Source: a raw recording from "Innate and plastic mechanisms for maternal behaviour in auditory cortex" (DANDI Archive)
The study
The authors imaged calcium in excitatory or inhibitory neurons of the auditory cortex of female mice while playing pure tones, recorded pup distress calls, or calls morphed in tempo. They ask how much of the cortex's sensitivity to pup calls is innate, and how experience with pups and oxytocin shape it.

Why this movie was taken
It is one of many recordings made before and after virgin females were co-housed with a mother and litter. This one is a baseline recording from a pup-naive virgin (C57BL/6), during pure tones in half-octave steps; sound times are not stored. One grey panel shows in vivo two-photon imaging of a calcium indicator (type not recorded) in inhibitory neurons; a cell brightens as calcium rises with firing. The clip covers 0 to 58.62 s, 230 frames about 0.26 s apart, from raw frames 251-484 of 1450. A 5-frame running mean (1.3 s) and 1.1 px smoothing blur brief events; fine flickering grain is photon noise. Contrast is fixed; motion and bleaching are not corrected, so shifts of the tissue or focus can mimic brightness changes. Scale and orientation are unknown.

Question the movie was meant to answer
Do inhibitory neurons of a pup-naive female change in calcium during tone playback, and which cells, when and how strongly?

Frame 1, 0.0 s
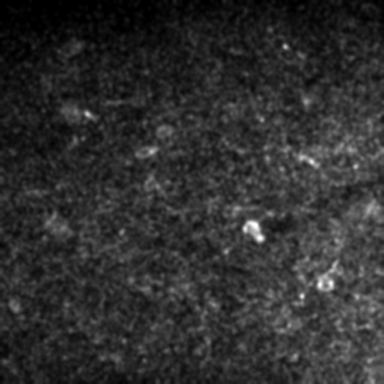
Inhibitory neurons, a sparse minority among the excitatory cells of auditory cortex, carry the calcium indicator here, so the wide dim areas are mostly unlabelled cells and fine labelled processes. In other work, a tone reaches these neurons through thalamic and local excitatory inputs. Their spikes open voltage-gated calcium channels, the indicator brightens within a fraction of a second and fades over a second or so, and the GABA they release limits how strongly and how long neighbouring excitatory cells fire. The recording asks which of these cells respond to simple tones before the female has any experience of pups.

At this moment only a few cells stand out. One soma shows a bright cytoplasmic ring around a dark nucleus, with a dendrite leaving it, as expected of a healthy neuron whose indicator stays out of the nucleus. A paler oval soma and several faint round ones probably rest at low calcium or lie partly out of focus. The brightest body, compact and knobbed, has no clear dark nucleus; it could be an active neuron, a strongly expressing or unhealthy one, or autofluorescent material. One frame cannot separate firing from indicator level, so these intensities serve only as each cell's starting point.

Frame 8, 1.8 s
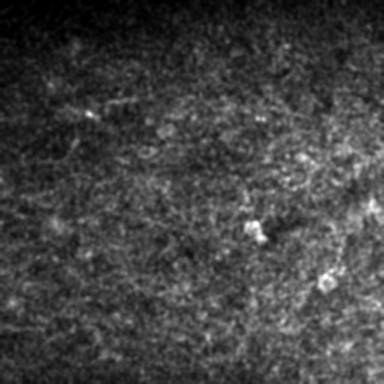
Inhibitory dendrites and axons across the whole field take up calcium together, lifting the neuropil by roughly 70% between 1.0 and 1.8 s, after a slight dimming over the first second. Nearly every region gains at once, as expected of a shared volley rather than of a new layer sliding into focus. A tone is the likely trigger: in other recordings of this study, most large rises of this kind come at one fixed point of a 5.1 s cycle counted from the start of recording, and this rise falls at that point. In other work, parvalbumin, VIP and somatostatin neurons of mouse auditory cortex all show sound-evoked activity (PMC10345144).

The ring-shaped neuron joins in. Its cytoplasm brightens more than the tissue around it while its nucleus stays dark, and a beaded process lights up beside it, so it probably fires. The straight process and bright spot far from it also strengthen.

The oval soma keeps its brightness and only loses contrast as the neuropil around it rises, and the compact body gains no more than its surroundings. Sounds can also trigger small body movements (PMC13326863), so some motion may be mixed in.

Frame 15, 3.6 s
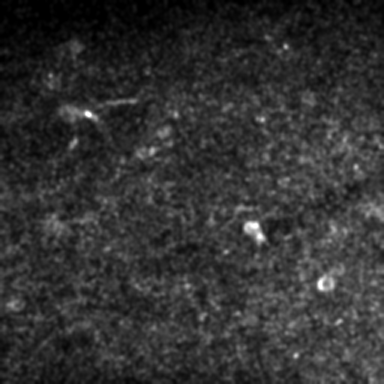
The shared calcium rise in the inhibitory processes crests near 2.3 s at about twice its starting level, then falls between 2.6 and 3.6 s. Calcium clearance and indicator unbinding after a brief volley would give this decline, which the running mean stretches. The ring-shaped neuron's cytoplasm peaks at 2.3–2.6 s, more than half brighter than at 1.0 s, with the nucleus still dark, and has lost most of that gain by 3.6 s. The gain exceeds that of the neuropil around it, so the soma probably fired. Its beaded process sharpens and fades with it.

Far from that cell, a thin straight process and the bright spot near it brighten about threefold, more than the neuropil, and peak slightly later, at about 2.6 s. With the diffuse body beside them, they may belong to one strongly driven neuron whose soma lies just out of focus.

The compact body gains less than its surroundings, so it shows no response of its own. The paired somata and the dark gap beside the compact body, probably a vessel, change mainly in contrast as the neuropil rises and falls, although a small depth change cannot be excluded.

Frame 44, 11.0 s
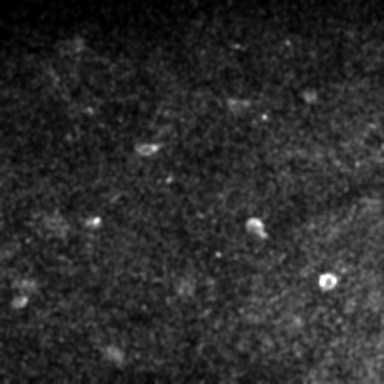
After the shared response the tissue drifts in depth, and the ring-shaped neuron may fire again. The straight process and its bright spot are back to about their starting level by 4.9 s, as calcium clearance predicts. From about 5.5 to 8 s the cells then slide sideways together. The compact body's knob weakens, other somata and a small bright body come into view, and the tissue edge along the probable vessel changes, so a different layer really has entered the plane.

The ring-shaped neuron is the best candidate for activity. It is palest near 6.1 s, then its cytoplasm brightens by about half through 7.2–7.7 s, first with the nucleus still dark, while the compact body fades. This falls one 5.1 s cycle after the first response, so a tone could have driven it, although the neuropil gains little. From 8.2 s its nucleus fills in, so the section through it shifts and its bright ring at 11.0 s may mix calcium and focus.

The lower of the paired somata now shows a dark nucleus. It and a soma at the far edge of the field brighten by 9.7–10.2 s and are paler at 11.0 s, as calcium transients might. They peak about halfway through the cycle, so a prompt response to a tone is unlikely, and refocusing remains possible.

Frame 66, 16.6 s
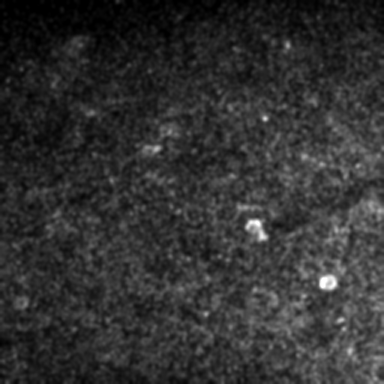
The ring-shaped neuron gives the clearest candidate transient of this interval, although the tissue again changes depth around it. Its cytoplasm pales and its ring breaks up by 14.8 s, then brightens by 15.6 s and further by 16.6 s. The first step comes before most of the nearby neuropil rises and while the compact body barely changes, so a burst of its own spikes is possible. Its nucleus is less distinct at the end, however, so a new section through the soma could do the same.

Focus better explains the losses elsewhere. Between about 12.8 and 14.8 s several somata fade or vanish, the lower paired soma thins to a faint ring, and a pale body appears beside the fading oval soma.

The compact body and its knob brighten until 12.8 s, then dim into an arch around a paler interior. That shape makes a neuron with a process more likely than an autofluorescent lump; whether it fired remains unclear.

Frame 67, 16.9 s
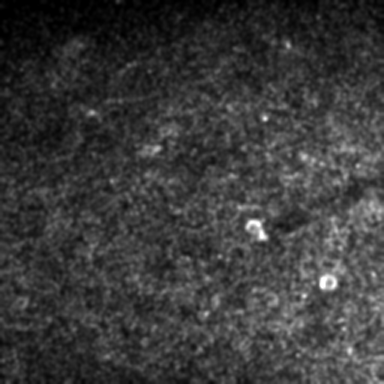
Inhibitory processes across the field begin to take up calcium together, gaining about a fifth in this single step. The rise comes three 5.1 s cycles after the one that began near 1.3 s, so another tone probably drives it, even though the two cycles between brought no clear shared rise. As the neuropil brightens, thin processes emerge far from the ring-shaped and compact cells, the probable vessel gap stands out more sharply, and a pale soma near the field's edge loses its compact outline. All of these would follow from a brighter background without any new depth.

A small depth shift probably accompanies it. The ring-shaped neuron's nucleus darkens while its cytoplasm stays bright, and calcium would not be expected to clear from a nucleus in a quarter of a second while the cytoplasm keeps its signal. The filled-in look at 16.6 s was therefore probably partly an off-centre section, which weakens that brightening as evidence of a transient, although the ring's persistent brightness still allows raised calcium.

The compact body shows a bright arch around a dim interior, which strengthens the case that it is a neuron with a process.

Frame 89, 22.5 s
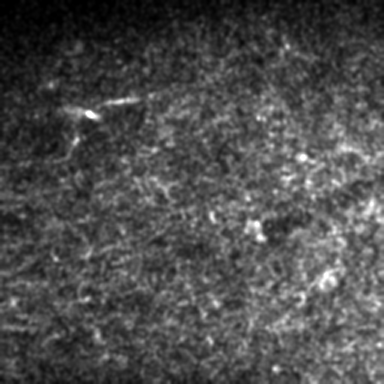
Inhibitory processes across the field respond together twice, about five seconds apart. The rise that began at 16.9 s peaks near 17.7 s, roughly 75% above its earlier level, and decays by about 19 s. After some three dimmer seconds a second rise starts at about 21.8 s and is close to its crest by 22.5 s, nearly as strong as the response at 2.3 s. The 5.1 s spacing matches the cycle seen in other recordings of this study, so successive tones are the probable cause.

The ring-shaped neuron fades gradually until 21.5 s, as calcium clearance or defocus could explain. It then regains nearly half of its brightness by 22.5 s, about twice the gain of the neuropil around it, with the nucleus still dark. Its dendrite lights up with both neuropil rises, the second time with another process on the opposite side, so soma and dendrites probably fired together. The compact neuron turns patchy but gains no more than its surroundings, so it shows no response of its own.

The straight process, its bright spot and a curved branch below the spot brighten at 17.7 s and again, more strongly, by 22.5 s. Their repeated joint response suggests that they belong to one neuron.

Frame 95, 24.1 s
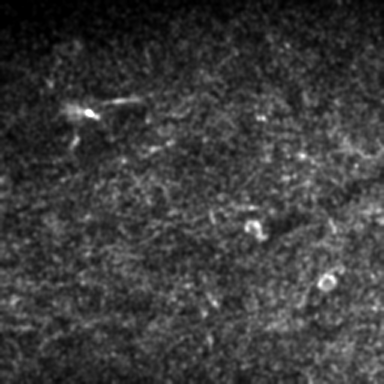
The shared response of the inhibitory processes ends: it holds until about 23.0 s, then fades over the next second, most clearly around the ring-shaped and compact neurons. Calcium being pumped out after a common volley explains this decline, although the running mean blurs its true rate. Some of the signal remains at 24.1 s.

The ring-shaped neuron gives up only part of its gain and becomes a crisp round ring, while the process beside it fades. Its sharper outline follows largely from the dimming neuropil around it, and calcium is expected to linger longer in a soma than in thin processes. The compact neuron regains its arch around a dark interior, so a small change in section may accompany the decline.

The bright spot outlasts the neuropil, while the straight process dims slightly and the lower part of the curved branch fades. The diffuse glow beside the spot has strengthened by 23.6 s and stays high, perhaps a soma of the same neuron just out of focus. Thin branches clearing calcium before thicker parts near the soma would give this order.

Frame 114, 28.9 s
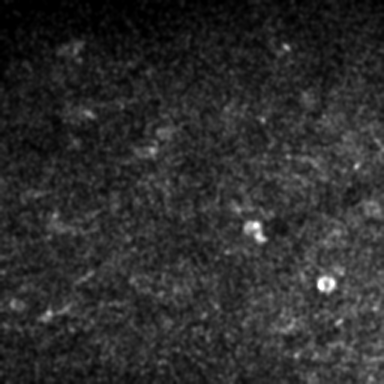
The ring-shaped neuron gives its clearest sign of firing so far. Its cytoplasm pales by 24.8 s, recovers unevenly and is a thin ring at 26.6 s, then brightens through 27.4 s to a peak at 28.2 s, more than half above its low. The nucleus stays dark, the outline stays round and the compact neuron changes little, so a burst of spikes is the best reading. By 28.9 s the soma is still bright, as slower somatic clearance would allow.

Neuropil across most of the field rises with it by about a quarter, peaking near 27.9 s, one 5.1 s cycle after the last response. This is probably another tone that drove the wider population only weakly. The ring-shaped neuron gained several times as much as the tissue around it, whereas the bright spot barely responded. Such a mismatch would fit cells tuned to different frequencies, but that is a guess.

Before this, the straight process fades first, then the bright spot, then the glow beside it, as a prolonged calcium decay in one neuron might. In the last step the tissue shifts slightly, the compact neuron's interior fills in and a branched process appears far away, so that late change is probably refocusing.

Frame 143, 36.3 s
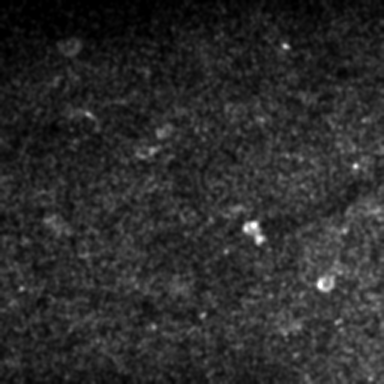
The ring-shaped neuron's raised calcium declines first. Its cytoplasm dims between 28.9 and 30.2 s while the nucleus stays dark and the outline round, as calcium extrusion after the burst would predict. The plane also moves a little in that step, and the branched process far away disappears, so some of the loss may be focus.

A weak shared rise follows in the inhibitory processes, about 20% in most regions with a peak near 31.0 s, and the bright spot roughly doubles with it. It comes about three seconds after the last response, off the 5.1 s cycle, so spontaneous cortical activity or a late response fits better than a new tone onset. The next point of the cycle, near 33.1 s, brings no clear rise.

From 32.8 to 35.1 s the ring-shaped soma is paler and its nucleus partly filled in, then at 36.3 s a dark nucleus returns inside an uneven, open-sided ring. An off-centre section explains this better than firing. The compact neuron stays bright, and a thin process beside it appears, vanishes and returns. Far away, the soma near the tissue's dim margin and the lower paired soma end as faint rings.

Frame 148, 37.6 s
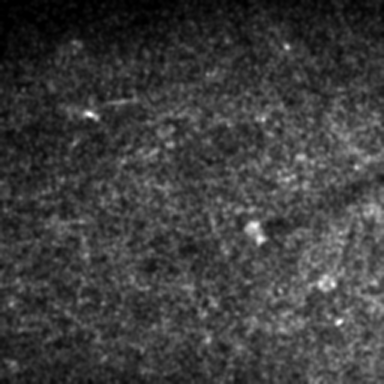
Inhibitory processes across the field take up calcium together again, with little change until about 36.9 s and then a fast rise through 37.6 s, strongest around the ring-shaped neuron and across the probable vessel from it. This lies two 5.1 s cycles after the response that peaked at 27.9 s. Another tone is therefore the likely cause, and the cycle between them may have carried a tone that drove these cells weakly.

The somata contribute little of their own. The ring-shaped neuron looks patchy and broken but keeps its brightness, and the compact neuron holds steady. The soma near the dim margin and the lower paired soma lose contrast against the rising neuropil without fading themselves.

The straight process and its bright spot brighten about twofold with the neuropil, as they did before 22.5 s. Their repeated joint response points to one neuron driven on several cycles. The dark gap beside the compact neuron deepens only relative to its surroundings. A sound-evoked movement could add some change of depth, as the patchy ring suggests, but the near-uniform gain across the field favours shared input.

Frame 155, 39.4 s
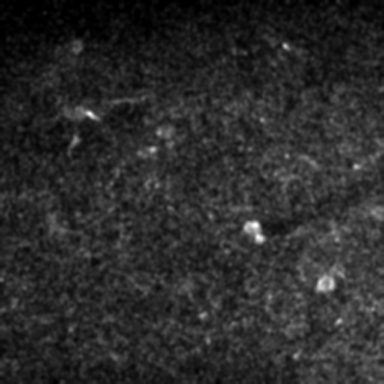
The shared response of the inhibitory processes peaks around 37.9–38.1 s, about 70% above its level before the rise, then falls steeply by 38.9 s and further by 39.4 s. Calcium clearance after a brief common volley explains this course, which resembles the decline after 22.8 s.

The ring-shaped neuron closes into a crisper ring and brightens slightly until 38.4 s, then returns to its earlier level. Its gain is smaller than that of the neuropil around it, so a response of its own is not clear this time, unlike at 28.2 s. A thin dendrite-like process above it sharpens around 38.4 s and then fades with the neuropil, as local dendritic calcium would. Its nucleus looks paler by 39.4 s, so the section may also shift a little.

The compact neuron rises and falls with its surroundings and again shows no response of its own. A glow and curved branch beside the bright spot strengthen with it and then fade, consistent with one responsive neuron. The soma near the dim margin also regains contrast as the neuropil dims, without a clear transient.

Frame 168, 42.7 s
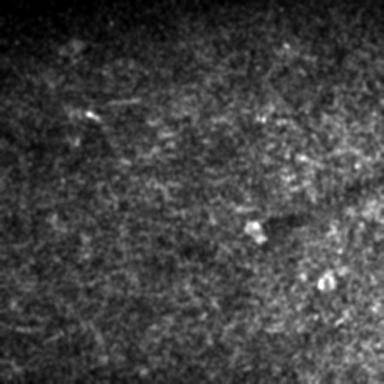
A further shared rise begins in the inhibitory processes, and this time the ring-shaped neuron brightens with it. The neuropil stays dim until about 41.0 s, creeps up through 42.2 s, then jumps by 42.7 s, most strongly on both sides of the probable vessel near that neuron. The jump comes one 5.1 s cycle after the previous rise, so a tone driving many inhibitory dendrites and axons at once is the likely cause.

The straight process, nearly lost by 41.0 s, returns with its bright spot, and a short process across the vessel strengthens, as local dendritic calcium would make them do. Thin processes emerge far away. The paired somata and the soma near the dim margin lose contrast against the brighter background but do not themselves fade.

The ring-shaped neuron's cytoplasm is bright around a sharply dark, slit-like nucleus. The nucleus and cytoplasm keep about the same brightness ratio as before, which favours some spiking over a new section through the cell. The compact neuron gains no more than its surroundings.

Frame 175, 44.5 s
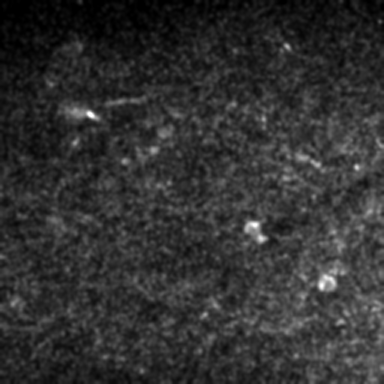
The shared response of the inhibitory processes crests around 43.3–43.5 s, nearly 90% above its level at 41.8 s, and then collapses within about a second, ending below its level at 42.7 s. Calcium clearance after a brief volley would fade this fast. The response has the same time course as the earlier ones, and many of the same processes brighten in it, as repeated input to the same inhibitory cells would produce.

The ring-shaped neuron takes part. Its cytoplasm is brightest at 43.0–43.5 s, gains more than the neuropil around it, and dims by 44.5 s. Its ring opens on one side where a beaded process, probably its dendrite, lights up, then closes as the process fades; the nucleus is paler at the end, so a small shift in section may contribute.

Across the probable vessel from it, a short process brightens by 43.3 s and then fades, which fits local dendritic calcium. A glow spreads beside the bright spot, probably the out-of-focus soma of the same neuron. The compact neuron rises and falls with its surroundings, and a pale round soma below the straight process regains contrast as the neuropil dims.

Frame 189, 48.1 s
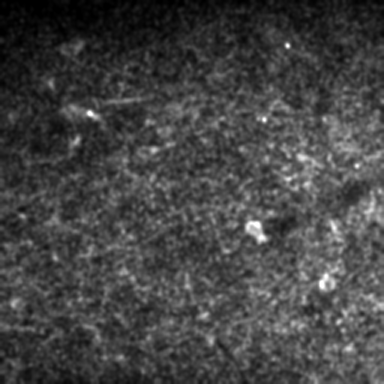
Another shared rise begins in the inhibitory processes, again one 5.1 s cycle after the last. The neuropil is low until about 47.1 s, then rises by 47.6 s and faster by 48.1 s, strongest on both sides of the probable vessel near the ring-shaped neuron. Three rises in a row at this spacing, at the point of the cycle where other recordings of this study respond, make tone-evoked input the best explanation. Small movements triggered by the same sounds could add to it.

During the dim phase the straight process and bright spot lose their calcium signal while the paired somata and the soma near the dim margin stand out; the new rise reverses this. The short process across the vessel returns in place, and a beaded one appears between the vessel and the ring-shaped neuron, probably dendrites taking up calcium.

The ring-shaped neuron forms a clean ring with a dark nucleus before the rise, then gains a small knob above, perhaps a dendrite base, while its cytoplasm brightens only modestly so far. The compact neuron brightens between 44.5 and 46.3 s, when the neuropil is low, and holds that level. This could be firing of its own or a better-centred section.

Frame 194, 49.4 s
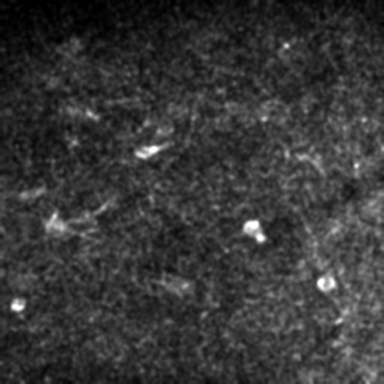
The shared response of the inhibitory processes crests near 48.4 s, about 80% above its earlier level, and then falls quickly through 49.4 s, and a different set of inhibitory cells takes its place. As it falls, an elongated soma beside the upper paired soma, a multipolar cell with branching processes and a compact soma at the field's edge emerge by 48.9 s and strengthen, followed by a diffuse body.

Delayed firing by several cells, about a second after the shared volley, could brighten them together, for example as a late or sound-offset response. Depth could also contribute: whole branches come into view, and several of these cells appeared together near 10 s, when the tissue had clearly drifted. The sideways shift is much smaller now, however, and the compact neuron keeps its shape, so neither explanation is settled. The straight process, its bright spot and the short process across the vessel fade as their calcium clears.

The ring-shaped neuron loses its knob and closes around a paler nucleus while its cytoplasm stays bright, consistent with a dendrite dimming after the response. The compact neuron brightens slightly at 48.9 s, too little to count as a clear transient.

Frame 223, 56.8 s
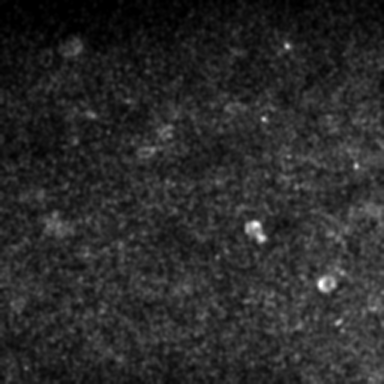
The inhibitory cells that emerged at 49.4 s lose their brightness over about two seconds. The elongated soma, the multipolar cell and the compact soma at the field's edge peak together near 50 s, fade steeply by 52.0 s and then linger as dim haze. Calcium clearance after shared firing could produce this, but the multipolar cell's branches break into puncta before fading and the process near the ring-shaped neuron vanishes with them, so a return in depth also fits. The elongated soma ends as a faint ring around a dark interior beside the upper paired soma. It is therefore the lower paired soma, and its bright phase is a reasonable candidate transient.

No shared rise appears near 53.5 s, the next point of the 5.1 s cycle. Other recordings of this study also skip some cycles, as expected if some tones drive these cells weakly.

The ring-shaped neuron does change. It dims to a low near 51.7 s, brightens by about a quarter to 53.8 s, holds until about 55.5 s with its nucleus dark, and dims again by 56.8 s. Prolonged firing is possible, but so is a slow change in section. The compact neuron shows no clear transient.

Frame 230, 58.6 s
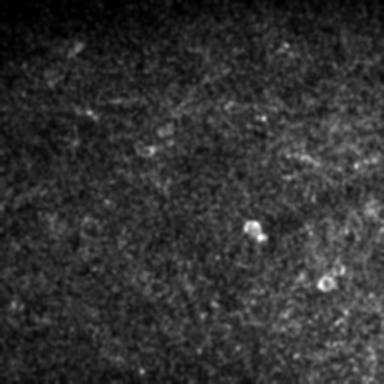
A last shared rise begins in the inhibitory processes, two 5.1 s cycles after the response at 48.4 s. The neuropil barely changes until 57.3 s, then brightens from 57.9 s, most around the ring-shaped neuron and across the probable vessel, and is about 20% up when the clip ends. The end of the clip coincides with the expected peak, so its full size is unknown. Its timing fits another tone, and the gap near 53.5 s need not mean that the cycle stopped; a tone that drove these cells weakly would leave one.

The ring-shaped neuron brightens again over the last second while keeping its dark nucleus, and a small loop, perhaps a dendrite base, strengthens beside it, so it may be joining the response. The straight process recovers weakly and the short process across the vessel shows little change. The compact neuron stays bright without a burst of its own.

Several inhibitory cells of this pup-naive female therefore probably respond to the tones. Which tone caused which response cannot be told without the sound times.

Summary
Inhibitory neurons in auditory cortex take up calcium when they spike, and the GABA they release restrains neighbouring excitatory cells; in other work, tones recruit them through thalamic and local inputs. Here their dendrites and axons brighten together near 2.3, 17.7, 22.8, 27.9, 38.1, 43.3 and 48.4 s, and again from 57.9 s to the end. These times lie on one 5.1 s cycle. Other recordings of the same study, in this mouse and others, respond at the same point of that cycle counted from the start of recording, so the sounds are the probable cause. The larger responses raise the neuropil by 70–100% almost everywhere and fade within one to two seconds, as calcium would after a shared volley. The ring-shaped neuron brightens beyond its surroundings in several of them, most clearly from 26.6 to 28.2 s. A straight process, bright spot and curved branch respond repeatedly, probably as one neuron. The compact neuron shows no convincing response. The tissue does drift in depth, most clearly from about 5.5 to 14 s, and small shifts occur later.

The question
The movie answers mostly yes. Inhibitory processes across the field change together on about eight of twelve cycles, from roughly 20% to a doubling, and cycles near 7.5, 12.6, 33.1 and 53.5 s bring little or no shared rise. Among somata, the ring-shaped neuron is the best responder: its cytoplasm gains more than half near 2.4 and 28.2 s, and less near 22.5 and 43.3 s, while its nucleus stays dark. It adds little near 38.1 s. The lower paired soma, the multipolar cell and the soma at the field's edge brighten near 50 s, about one and a half seconds after a shared response, and may be late responders or cells entering focus. Without sound times no response can be assigned to a frequency, and sound-triggered movement may add to the signal. The movie does not show that the other cells were unresponsive.

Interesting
1. Responses differ greatly in size from cycle to cycle, and some cycles are nearly silent. I am fairly sure that the timing follows the sounds; that the size reflects tone frequency is a guess. The stimulus log, repeats of each tone and silent trials would test it.

2. The ring-shaped neuron and the neuropil do not scale together: the soma gains most near 28 s, when the neuropil and the bright spot respond weakly. They may be tuned to different tones. My confidence is moderate, because light from the neuropil also enters the soma's signal. Soma-targeted indicator, or careful neuropil correction with repeated tones, would test this.

3. Several somata brighten together near 10 s and again near 50 s, off the main cycle. They could fire late or at sound offset, or they could lie in a layer that enters the plane when the tissue shifts. The first case had clear drift and the second much less, so I am unsure. Volumetric imaging with a calcium-independent fluorophore, together with recordings of movement, would separate these.

